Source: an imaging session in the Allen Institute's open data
# VIP cells in visual cortex ignore the first missing pictures, and part ways over arousal

Inhibitory neurons that make vasoactive intestinal peptide, or VIP cells, have two reputations in visual cortex. They are said to fire when an expected picture fails to appear, and to fire together when the animal is aroused. Fifteen VIP cells in one mouse bore out both, with large exceptions.

This mouse had never before seen a picture dropped from its task, yet the first 18 omissions drew almost nothing from the cells. The familiar omission response appeared only after about five minutes of flashing pictures. And while nine cells followed arousal as expected, four did the reverse during the task, bursting together when the pupil was smallest. Most of these cells' activity makes sense if the flashing pictures hold them down, and what we see is whatever escapes.

## The circuit and the experiment

Other work has established that VIP cells mainly inhibit other inhibitory neurons, above all the somatostatin cells that restrain the dendrites of excitatory neurons. Active VIP cells can therefore loosen a brake on the cortex. Somatostatin cells inhibit them in return, so the two form a seesaw. Strong visual contrast tips it toward somatostatin cells, while weak contrast and locomotion favour VIP cells (Millman and colleagues, eLife, 2020).

The cells described here lay 175 micrometres deep in primary visual cortex, in layer 2/3, of a four-month-old female. They carried the calcium indicator GCaMP6f and were imaged 31 times a second in the Allen Institute's Visual Behavior project. Activity is given as the percentage by which a cell brightened above its resting level, with fluctuations of the surrounding tissue removed. That level includes a large steady background, so the percentages understate the change, especially in faint cells. Stray light from the screen confirmed that picture times were right to within one imaging frame.

For an hour, a natural picture flashed for a quarter of a second, with half a second of grey between flashes. The mouse earned water by licking when the picture changed. It knew the eight pictures from ten earlier sessions. On this day, for the first time, occasional flashes were omitted, 172 in all. Five minutes of grey screen preceded the task. Another five followed it, and then came ten showings of a 30-second film.

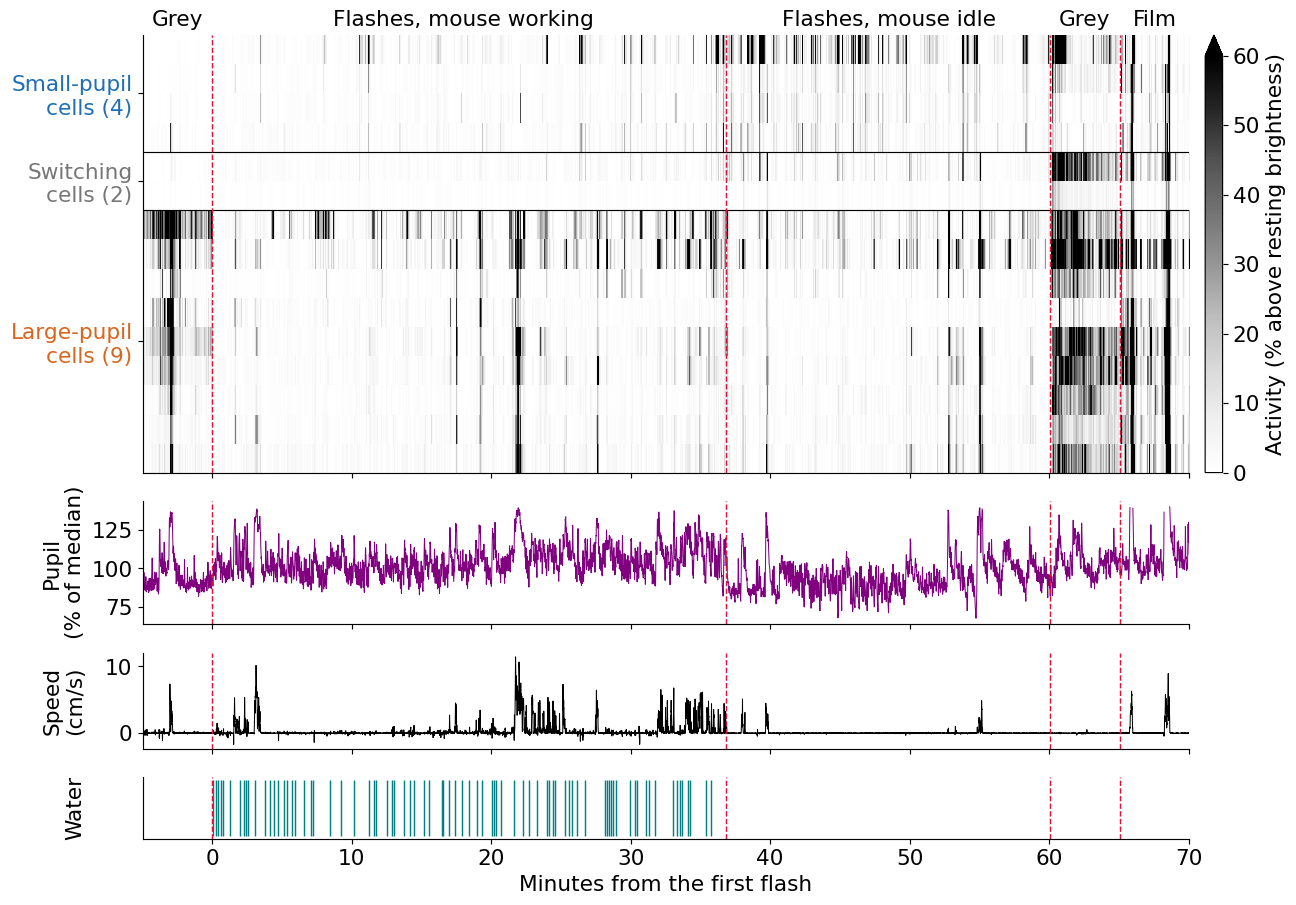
Each row of the upper panel is one cell, grouped as explained below. The mouse divided the hour in two by itself. For 37 minutes it worked, catching 76 of 115 changes, though it also licked on 6 of 15 sham changes and too early on nearly 300 trials. Then it stopped, and answered none of the remaining 136 changes. Its pupil was 11% narrower in this idle period. It walked for only 7% of the hour, so most of what follows describes a still animal.

## 1. Pictures silence the cells and gaps let them recover

No cell was excited, on average, by the onset of a picture. The population's firing, inferred from calcium, fell by about 80% within a tenth of a second of each flash. It climbed again late in the grey gap, a ramp that was clear in 11 of the 15 cells.

When a flash was omitted, the climb continued until the next picture cut it off. Inferred firing reached about five times its level at the end of an ordinary gap. All 15 cells rose more than at randomly shifted times, by 6.6% on average. The rise was the same for the 87 omissions with no walking or licking nearby. It was very unequally shared: two cells rose by about 25%, and three supplied 61% of the total.

This is the known behaviour of VIP cells with familiar pictures (Garrett and colleagues, eLife, 2020). The probable mechanism is inhibition recruited by each picture, perhaps from somatostatin cells, which wears off during the grey.

## 2. The first omissions drew almost no response

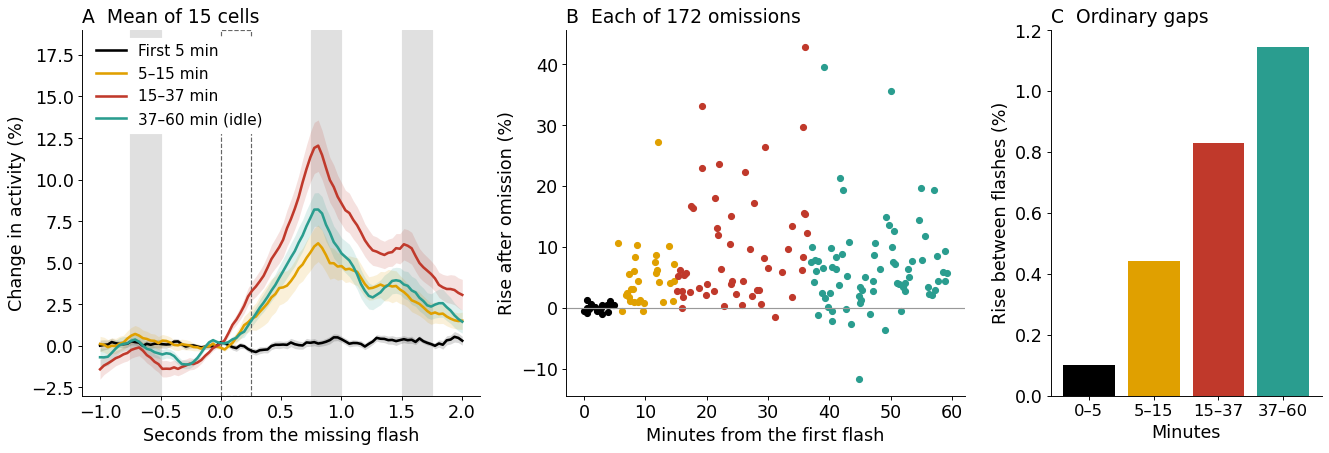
A cell that signals surprise should respond most to the first violations of a long-practised rhythm. These cells did the opposite. In panel A, shaded bars are flashes and the dashed outline is the missing one. The 18 omissions of the first five minutes raised activity by 0.1%, with a standard error of 0.2%. Omissions in minutes 5 to 15 raised it by 5.0%, and those in minutes 15 to 37 by 9.7%. The two strongest responders went from 0.4% and 1.9% at the start to 32% and 36%. The response then outlasted the mouse's interest, averaging 6.7% in the idle period.

The early silence was not for lack of engagement, since the mouse caught 10 of 14 changes in those five minutes. Nor does pupil size explain it. Among omissions with a mid-sized pupil, the response still grew from 0.1% to 4.6% to 8.2%. The mouse licked more at the start, but later omissions close to licks drew nearly full responses. The focus probably drifted: measured above the background, some resting cells doubled in brightness over the hour and others halved. However, the response grew both in cells that dimmed and in cells that brightened, and the two strongest responders had been plainly active on the grey screen before the task.

It is tempting to conclude that the circuit learned about omissions. Panel C argues against that. The small ramp in ordinary gaps, which the mouse had seen throughout training, was also nearly absent at first, and grew from 0.1% to 1.1% over the hour. What seems to have changed is the cells' readiness to fire in any gap.

Electrical recordings in the same task also show omission activity increasing through a session, and cortical firing ramping smoothly through the moment of the missing picture (Nitzan and Buzsáki, Science Advances, 2025). Here the growth began from practically zero. One guess is that picture-driven inhibition is at first strong enough to span even a long gap, and weakens over hundreds of flashes. A slow rise in excitatory drive would look the same. Calcium imaging can also miss sparse spikes, so the early silence may not have been complete.

## 3. Four cells burst when arousal dips

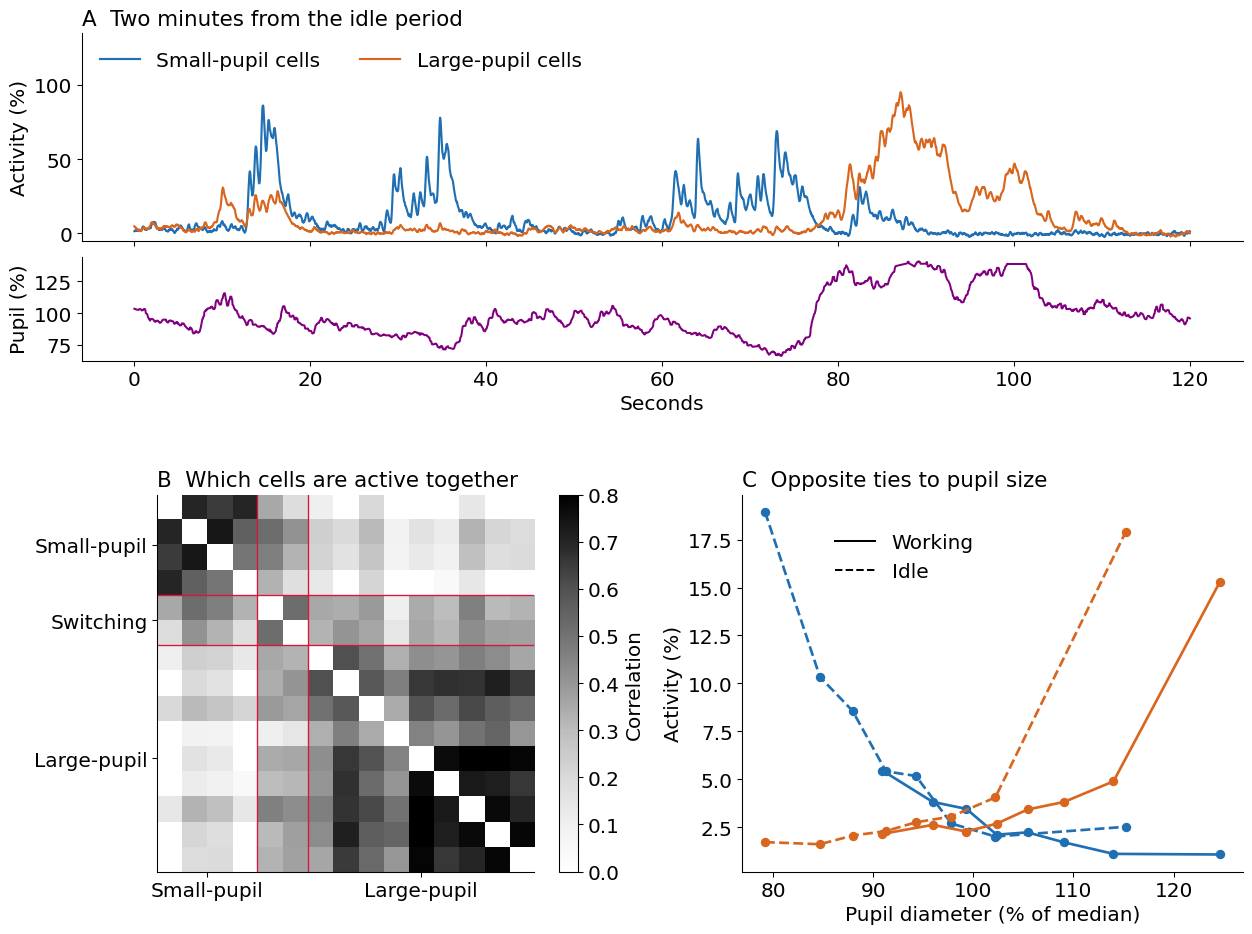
During the task the cells formed two main groups. Activity measured flash by flash was well correlated within a group of nine (0.58 on average) and within a group of four (0.64), but only weakly between the groups (0.12). All 13 cells kept their partners from the working period to the idle period. The remaining two switched, siding with the four while the mouse worked and with the nine afterwards.

The nine were conventional VIP cells, active when the pupil was wide. From the narrowest fifth of pupil sizes to the widest, their activity rose from 1.9% to 11.8%. Over the same range the four fell from 10.9% to 1.4%. Single-cell correlations with pupil size were +0.21 to +0.49 in these large-pupil cells and −0.17 to −0.38 in the small-pupil cells, all beyond chance. While the mouse worked and its pupil stayed fairly wide, the negative link was clear in only two of the four.

The small-pupil cells fired in shared bursts that pulsed with the rhythm of the flashes. Of 89 large bursts, 74 came when the pupil was narrower than it was a few seconds before and after, where chance would give about half. Bursts rose from 0.7 a minute during work to 2.7 a minute once the mouse quit. At equal pupil size, though, these cells were about equally active in both periods (panel C). They seem to follow momentary arousal, whether or not the animal is doing the task.

The split survived allowing for the picture shown, elapsed time, gaze and eyelid opening. It held when the mouse was still, although the nine's correlations with the pupil then fell below 0.3. Rapid brain motion correlated with no cell by more than 0.13. Nor was it light spilling between neighbours. Three small-pupil cells did lie close together, but the fourth was far across the field. It correlated with them at 0.49 to 0.70, and not at all with a large-pupil cell at most a third as far away.

Pupil dilation is known to track noradrenaline and acetylcholine signalling in cortex (Reimer and colleagues, Nature Communications, 2016), which probably drives the nine. The four might be a different molecular type. One VIP type, marked by the gene for reelin and thought to lie in layer 1, is more active at rest than during running (Bugeon and colleagues, Nature, 2022). Or they might be ordinary VIP cells on which moderate arousal brings more inhibition than excitation. This session cannot decide between the two.

## 4. Walking drove the cells least during the flashes

The mouse walked at similar slow speeds, 3.4 to 3.8 centimetres a second on average, in three settings. While it walked on the opening grey screen, the population's activity was 65%. While it walked during the flashes, activity was only 11%, or 25% at moments when the pupil was as wide as in the walk on grey. While it walked during the film, activity was 117%. Twelve of the 15 cells reached their highest level of the whole session in two bouts of walking during the film.

The film may not be the cause, because those bouts also brought the widest pupils of the session. The pupil, measured less reliably at such sizes, was about 155% of its usual diameter, against 135% for walking on grey and 122% for walking in the task.

The small-pupil cells stayed at 1.6% during walking in the task. They reached only about 5% during walking on grey, when the large-pupil cells were near 100%, so the groups can differ without any flashes. Yet they reached 79% during walking in the film. They are not simply cells that arousal switches off, though whether the film, extreme arousal or the late hour recruited them is unknown.

That locomotion acts differently on inhibitory cells depending on the visual scene is known (Dipoppa and colleagues, Neuron, 2018). A plausible reading here is that walking supplies excitation and the flashes cancel much of it. The evidence is thin, however. It rests on one 10-second walk on grey and 31 seconds in the film, against 248 seconds in the task.

## 5. The cells share two favourite pictures

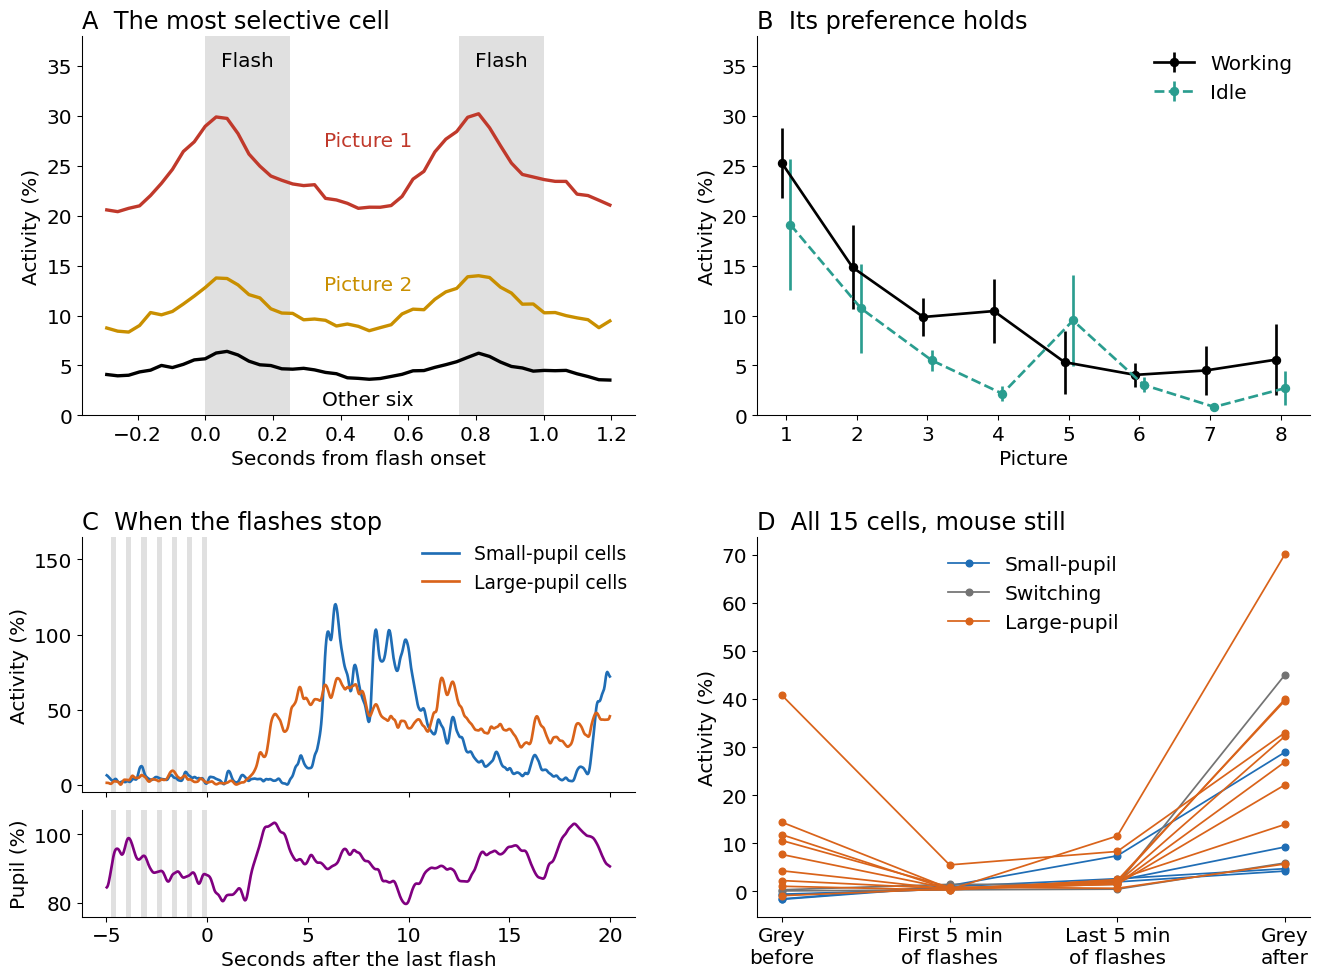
Although flashes cut the cells off, it mattered which picture was flashing. With the mouse still, activity depended on the picture in all 15 cells, even allowing for pupil size and time. The cells did not divide the pictures among themselves. Over the whole task, twelve were most active with the same one, called picture 1 here, and the other three with picture 2. Population activity averaged 8.0% during repeats of picture 1, 6.1% during picture 2, and 3.1% during the other six. Both arousal groups put the same two first, but the cells shared no order among the rest.

The most selective cell, one of the two strongest omission responders, averaged 23% with picture 1 and 5.5% with the six least effective pictures. Even its favourite picture did not trigger it. It climbed during the grey and fell after each flash began (panel A). Its preference was thus expressed while the picture was off the screen.

Picture 1 was this cell's best in every quarter of the hour. Six of the 15 cells kept their profile across the pictures from the working to the idle period, with correlations of 0.80 to 0.97, mostly owing to the two favourites (panel B shows this cell, with standard errors). The other nine did not do so reliably, at 0.5 or less. Eight of those were large-pupil cells, whose rare arousal bursts can swamp a modest preference. The size of the omission response depended detectably on the preceding picture in only one cell, about what chance would give.

The simplest guess is that the cells draw on a common pool of inhibition, and that two pictures recruit it weakly. Those pictures may have little contrast in the part of the scene this patch of cortex sees. The pictures were not available to test that.

## 6. When the flashes end, the cells are released for minutes

The longest spell of high activity came with a blank screen and a still mouse. Counting only still moments, the population averaged 3.4% in the last five minutes of flashes. In the first minute of grey it averaged 44%, and in the fifth minute still 15%, although the small-pupil cells largely subsided after one minute. All 15 cells were more active in this grey period than just before it (panel D). The mouse did not lick, and at matched pupil sizes activity was 22 to 26% on grey against about 3% during the task.

This was more than a return to the starting state. The identical grey screen had supported 6.8% before the task, which the first five minutes of flashes pushed down to 1.2%. After the task it supported 26%. The pupil was wider the second time, but at matched sizes activity was still about two to five times higher. Thirteen cells were more active on the second grey screen than on the first, including several that had been essentially silent.

The release began after about two seconds (panel C). The earliest large-pupil cells reached half their peak at about 3 seconds, and the small-pupil cells at about 6. The population peaked near 90% at 6.5 seconds. This happened only once, and arousal may have set the timing. The large-pupil cells took off just as the pupil widened by about a fifth, and the small-pupil cells after it narrowed again.

One guess ties the release to the growing omission response. Over an hour of suppression the cells, or their inputs, may compensate by becoming more excitable. That would show first as growing ramps in the gaps, and then as an overshoot that fades once the pictures stop. An unrelated drift in the animal's state cannot be excluded.

## 7. Changes and rewards barely register

The events that mattered to the mouse mattered little to these cells. A picture change raised activity by at most 0.3% over the preceding flash, against 6.6% for an omission. Changes that the mouse caught gave 0.7%, not reliably more than the 0.4% that accompanied unrewarded licks.

In the seconds after a reward the pupil widened by 11%, yet the population mean stayed flat. Beneath that average, the small-pupil cells fell from 3.2% to 1.0%, as their tie to arousal predicts. Four large-pupil cells rose by about 2%, but that group as a whole did not change reliably.

Reward activates most VIP cells across the cortex in mice learning a sound discrimination (Szadai and colleagues, eLife, 2022). Nothing so strong occurred here. The reward may have become too predictable, or the continuing flashes may have suppressed its effect as they seem to suppress that of walking.

## Quiet cells, and what the circuit may be doing

No cell was indifferent to everything shown. All 15 repeated their pattern above chance across the six showings of the film in which the mouse stayed still, though only loosely. But the task alone would have made some look nearly inert. The faintest cell, barely brighter than its surroundings, had no ramp between flashes and rose just 0.6% after omissions, yet peaked at 60% during walking in the film. Another modest cell leapt to almost 300% about a second after the film first replaced the grey screen, three times its highest level in the task. It stayed at about 30% or less at every later restart of the film, except one that fell during walking.

In this mouse, then, VIP activity reflected how long the screen had been blank, which picture had been flashing, how far the session had run, and arousal. If these cells loosen the cortical brake as other work suggests, they do so between familiar pictures, and more after the opening minutes. One set would do it when the animal is alert and another when its arousal sags. Whether the two sets act on different targets is unknown, because no somatostatin or excitatory cells were recorded.

